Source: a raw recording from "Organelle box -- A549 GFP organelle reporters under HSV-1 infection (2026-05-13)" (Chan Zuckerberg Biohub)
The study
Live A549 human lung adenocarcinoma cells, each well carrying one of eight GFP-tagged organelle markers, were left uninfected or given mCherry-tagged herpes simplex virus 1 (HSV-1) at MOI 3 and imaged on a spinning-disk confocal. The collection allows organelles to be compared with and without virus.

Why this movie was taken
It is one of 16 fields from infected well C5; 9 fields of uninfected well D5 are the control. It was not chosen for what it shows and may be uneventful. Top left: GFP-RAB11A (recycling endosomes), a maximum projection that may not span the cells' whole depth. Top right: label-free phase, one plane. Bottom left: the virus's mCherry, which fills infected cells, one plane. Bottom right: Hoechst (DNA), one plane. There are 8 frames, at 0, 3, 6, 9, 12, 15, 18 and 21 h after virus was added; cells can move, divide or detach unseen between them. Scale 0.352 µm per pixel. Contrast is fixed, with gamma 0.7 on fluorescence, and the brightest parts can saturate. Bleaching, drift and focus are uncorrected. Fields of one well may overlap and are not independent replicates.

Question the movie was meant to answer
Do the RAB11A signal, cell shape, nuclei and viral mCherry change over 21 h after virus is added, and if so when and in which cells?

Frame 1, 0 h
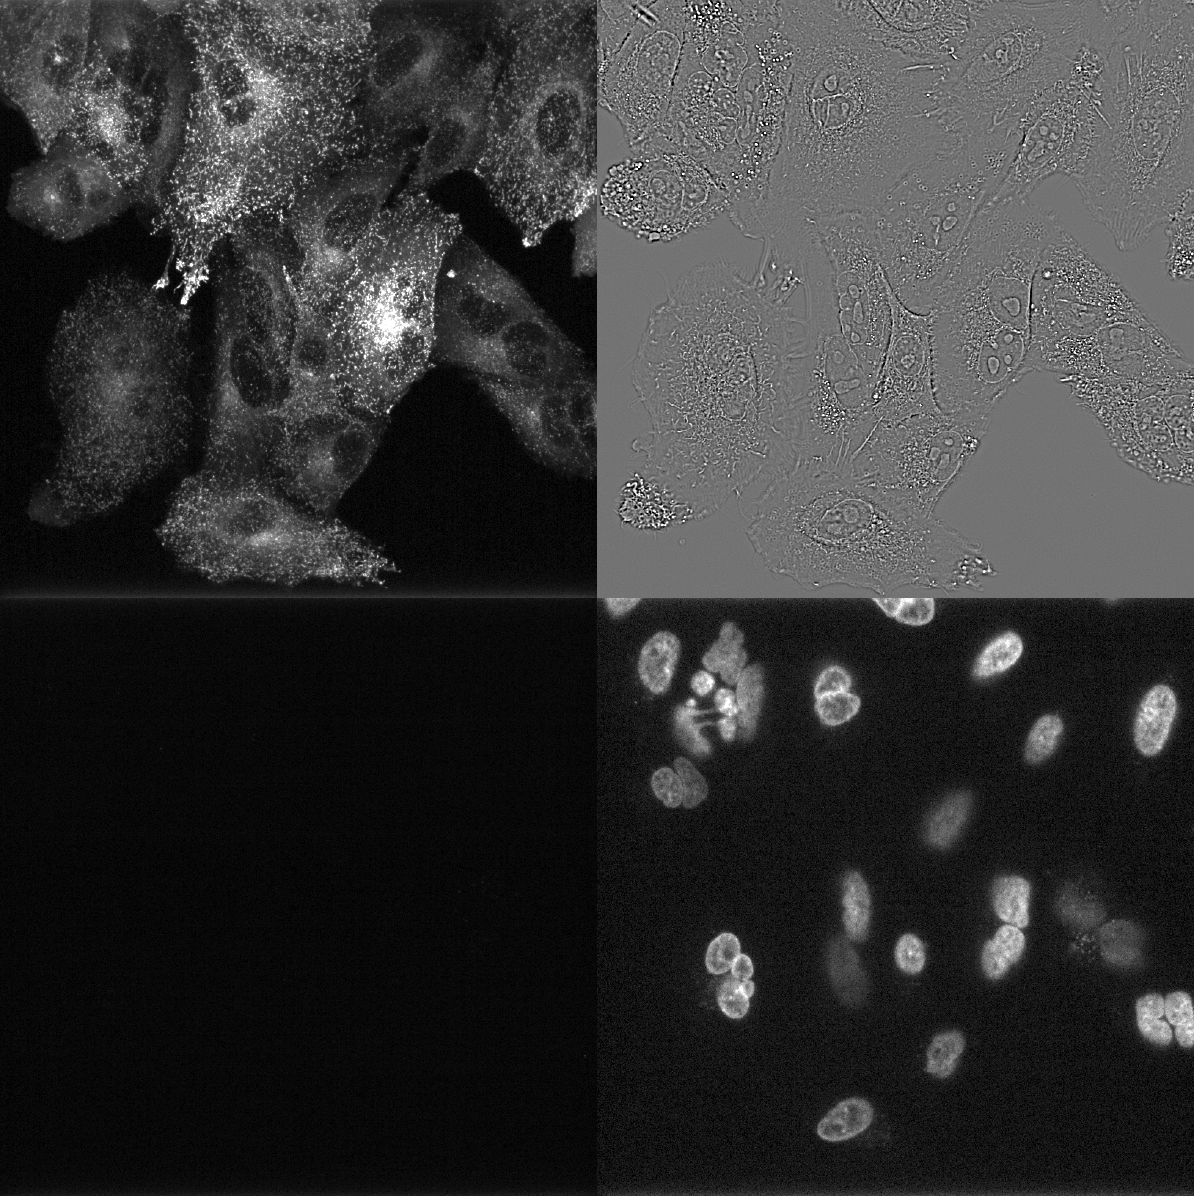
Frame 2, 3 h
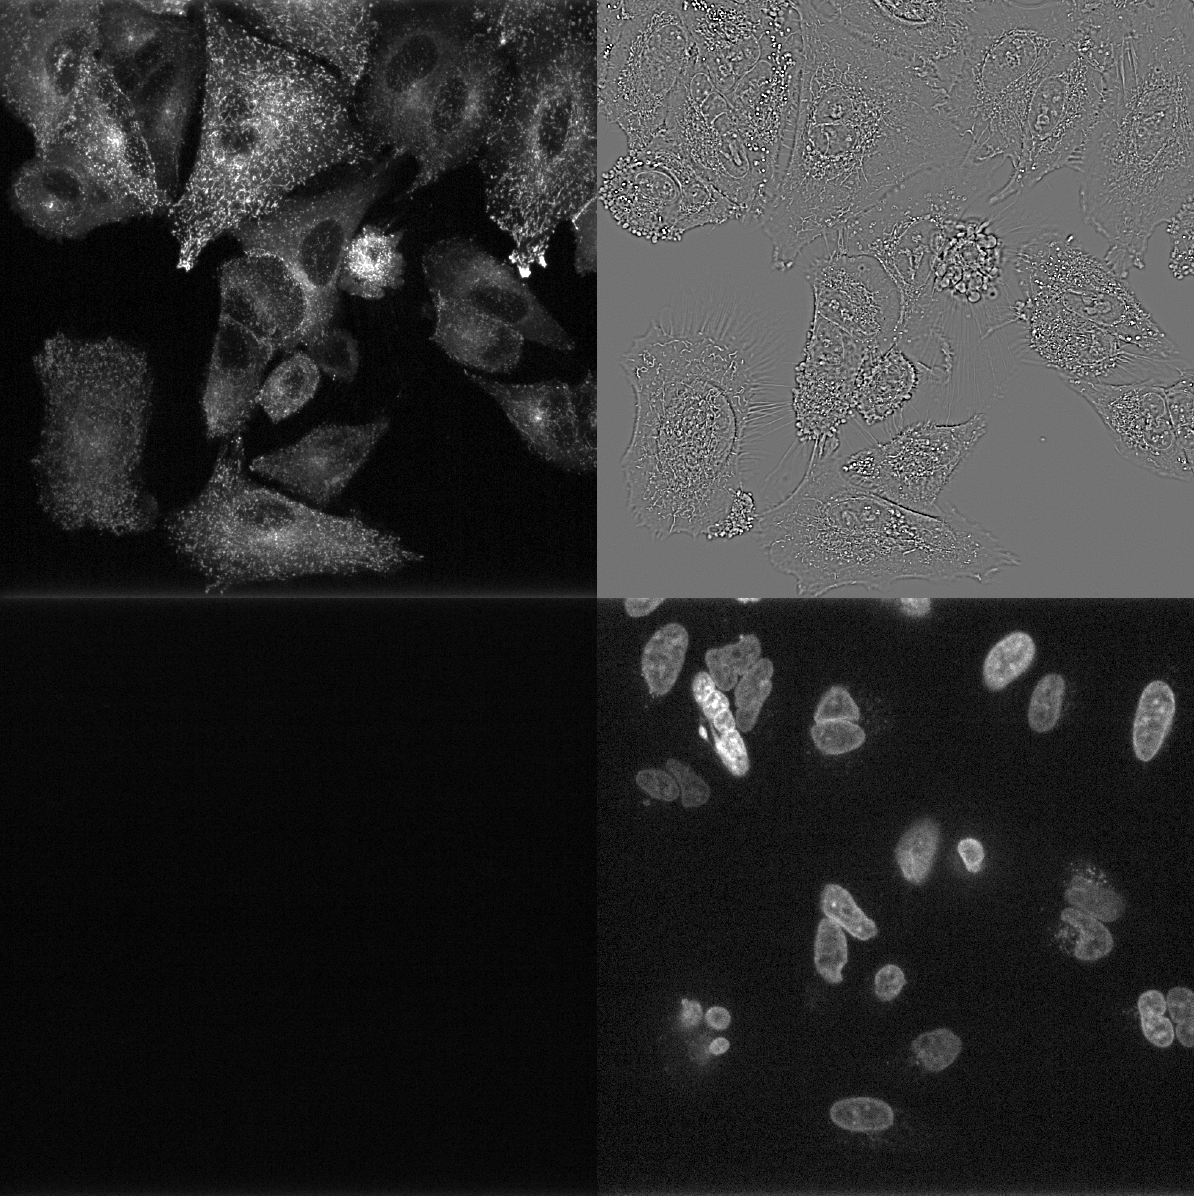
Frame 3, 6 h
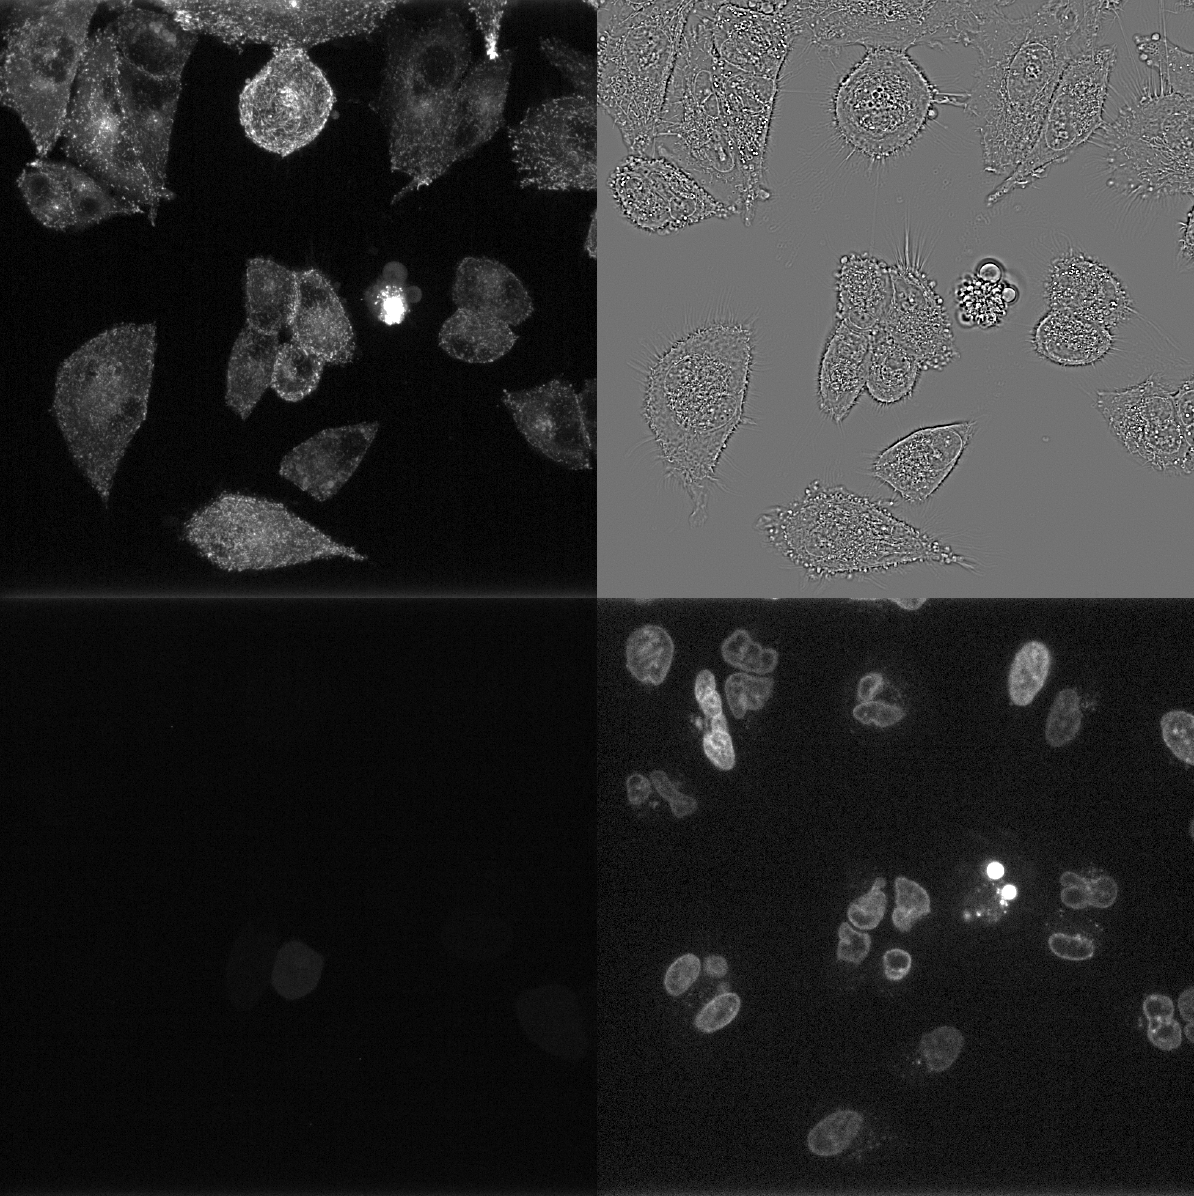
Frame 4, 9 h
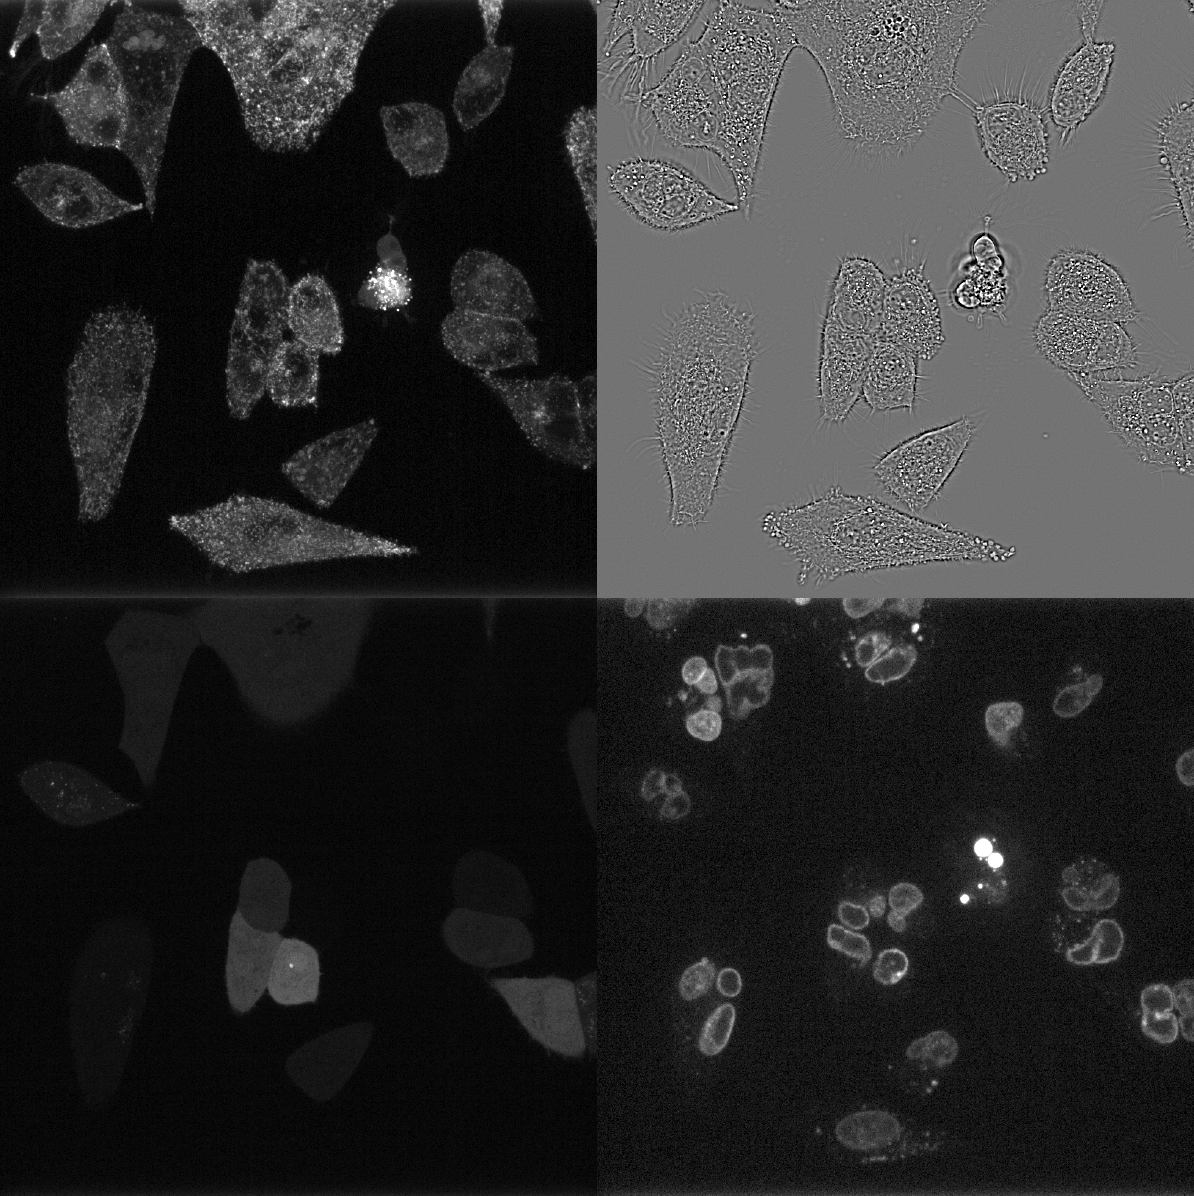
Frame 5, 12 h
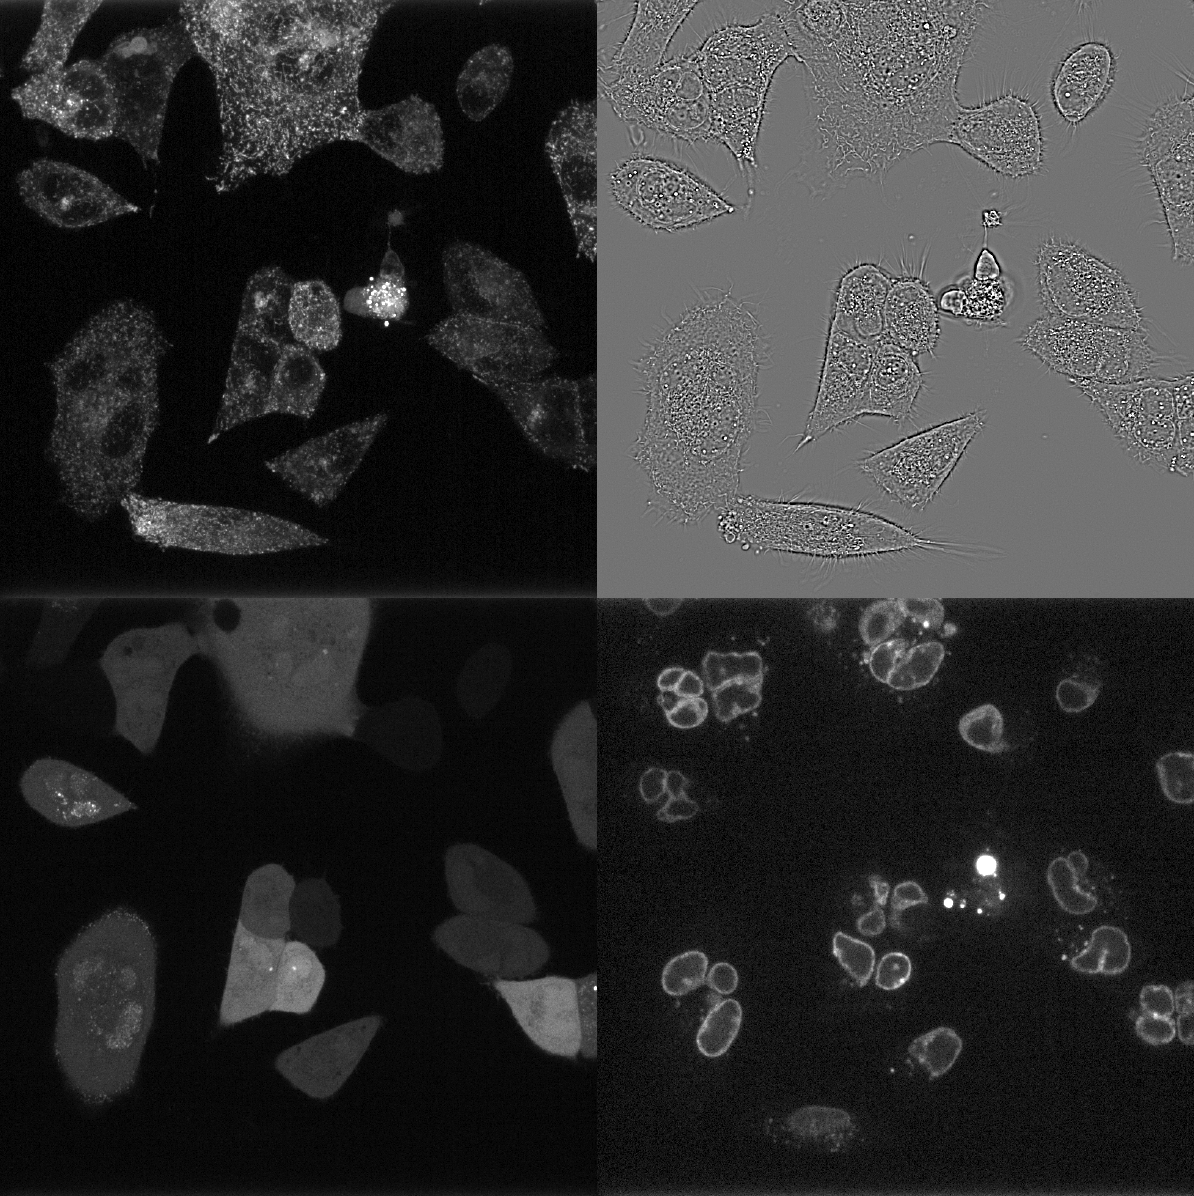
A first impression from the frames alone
Cells retract before any reporter is detectable, and contraction does not scale with later mCherry. Seen: cell cover falls from 72% at 0 h to 61% at 3 h, with no mCherry, then to 39% at 6 h, when only a few cells are faintly positive. Some cells with little or no mCherry contract strongly, and some later respread. Uninfected fields gained or held cover, and two other infected fields also contract. Inference: virus entry, incoming tegument proteins, immediate-early products or a factor in the inoculum may act on adhesion or actomyosin before the tagged product accumulates. Reporter maturation delay could account for part of the lead.

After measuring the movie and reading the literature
Herpes-infected cells shrink back before the reporter glows
Many lung cells given herpes simplex virus pull in their edges between about 3 and 9 hours, some before the virus's red tag can be seen (15 of 21 still-untagged tracked cells had lost over a quarter of their area by 9 hours), which looks like ordinary early virus damage seen ahead of a slow reporter.

What cannot be tested comes first: there is no virus-free or inactivated inoculum, no immediate-early marker, no inhibitor, and only one frame every 3 h. The cause is therefore inferred.

What is seen: A549 cells in the infected well pull in their margins, leaving retraction fibres in label-free phase as well as in GFP-RAB11A. Cover in the main field falls from 72% to 61%, 38% and 34% at 0, 3, 6 and 9 h. All three infected fields opened contract and none of three uninfected fields does. All infected fields are one well and all controls another.

The reader's cover numbers were right, but the 0-3 h step is clear in only one of three infected fields, is absent from phase texture, and partly reflects one dying cell. The robust loss is at 3-9 h.

Some contraction runs ahead of the reporter. At 3 h no infected field shows mCherry above the control range; at 6 h 9-14% of cell area is positive. Among tracked mCherry-negative cells, 24 of 57 had lost over a quarter of their area at 6 h and 15 of 21 at 9 h, against 11 of 85 and 11 of 77 control cells. So most negative cells had not contracted that far at 6 h, and in C5_12 their median was still 0.90. One bottom cell in the main field lost 58% between 3 and 6 h and stayed at background mCherry through 9 h.

Depth of contraction at 9 h is unrelated to reporter level (rho 0.04). Timing is weakly related: cells first positive at 6 or 9 h had shrunk to about 0.7 by 6 h and those first positive at 12 h to 0.96 (p 0.025 for earliest against late), but the latest classes, at 0.82 and 0.84, break the order, and positive and negative cells do not differ at 6 or 9 h. Half the nuclei were tracked and area is a proxy. Since mCherry is one plane, thickening of contracted cells could itself bring threshold crossing forward, and off-plane flat cells could read dim.

The simplest account is early viral cytopathic effect ahead of a slow reporter, since 95% of cell area is positive by 15 h. A shared inoculum or neighbour effect is a live rival. The nearest paper opened, PMC7948757, already places HSV-1 shape change before gC-mCherry; PMC5671993 shows reporter onset differing by over 3 h. What is left as new is tracked A549 area against reporter onset, from one well.

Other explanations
(a) Soluble inoculum factor, cytokine or pull/loss of neighbours, acting on all cells: about 20%. For: contraction does not differ between positive and negative cells at 6 or 9 h; longest-negative cells also shrink. Against: two of three fields show almost no cover loss by 3 h, where an agent present from 0 h might act sooner; weak ordering by onset. Not excluded.
(b) Entry or tegument proteins without viral gene expression: about 10%. For: precedes reporter. Against: main loss is at 3-9 h, later than expected for entry alone (inference). Untested.
(c) Well, medium or light differences: about 4%. For: one well each. Against: controls under the same imaging spread and divide.
(d) Image artefact: about 1% for the contraction itself. GFP dims and its projection may miss depth, but phase outlines and retraction fibres move. Artefact matters more for the lead and the ordering: mCherry is a single plane, so flat or off-plane cells could read dim, and a cell that shrinks gets thicker and more concentrated, which alone could make contracted cells cross threshold sooner. 3 h excerpting cannot resolve a lead shorter than one frame. mCherry saturation is negligible.

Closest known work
Nearest: PMC7948757 (opened, passages). HFF cells, eYFP-ICP0/gC-mCherry HSV-1: morphological changes 'seem to be initiated during stage 2', before gC-mCherry appears at stage 3, when cells usually start to round up. Same: shape change begins before an mCherry signal. Differs: gC-mCherry is a late fusion; staged images; no tracked spread area against uninfected fields in the passages read. Left as new: only the A549 tracked areas against reporter onset, from one well.
PMC6249643 (opened, passages): HeLa, HSV-1-GFP, MOI 10, HSV CPE from 8-10 h; early shrink-and-recover shown for vaccinia. Differs: coarse HSV times, no reporter lead.
PMC5671993 (opened, passages): Vero, mCherry virus, MOI 5; reporter onset differs by more than 3 h between cells, mostly 100-300 min. Differs: faster reporter; passages read do not relate onset to shape.
PMC10374626 (opened, passages): cell size uncorrelated with HSV-1 gene expression; a smaller, rounder HeLa subpopulation has higher viral expression at 12 h. Differs: fixed cells.
PMC5676043 (opened, passages): size and roundness tested as predictors of gene expression; not contraction after infection in the passages read.
PMC5850386 (opened, passages): review; US3-dependent stress-fibre disassembly. Mechanistic candidates only.
PMC5686157 (abstract only): cytomegalovirus M25 tegument protein and rounding; different virus.
PMC10385634 (abstract only): ICP4-associated Rap1b activation early in HSV-1 infection.

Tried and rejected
Hand-marked watershed of every cell: boundaries between touching cells failed, so only isolated cells kept. Untracked area per nucleus: the mCherry-positive versus negative difference changes sign with time (C5_12: 499 vs 1004 um2 at 6 h, 600 vs 252 at 12 h; C5_10 rho -0.26 at 6 h, +0.52 at 12 h), as cells fuse and respread; at 6 h C5_12 negatives (1004 um2) were no smaller than controls (862-947), a result against universal early contraction. Block-wise positivity in controls is unreliable where little background remains (D5_7 4-15%, D5_1 up to 33%); the 5-MAD measure gives 0-2% in controls at 0-9 h, but fails in D5_1 later (16, 9% at 12, 15 h). GFP dimming as the cause: rejected with phase. Retraction at 3 h in all infected fields: rejected. Strict onset ordering: not supported, as the latest classes break it. Not run: other infected and control fields beyond the five opened.

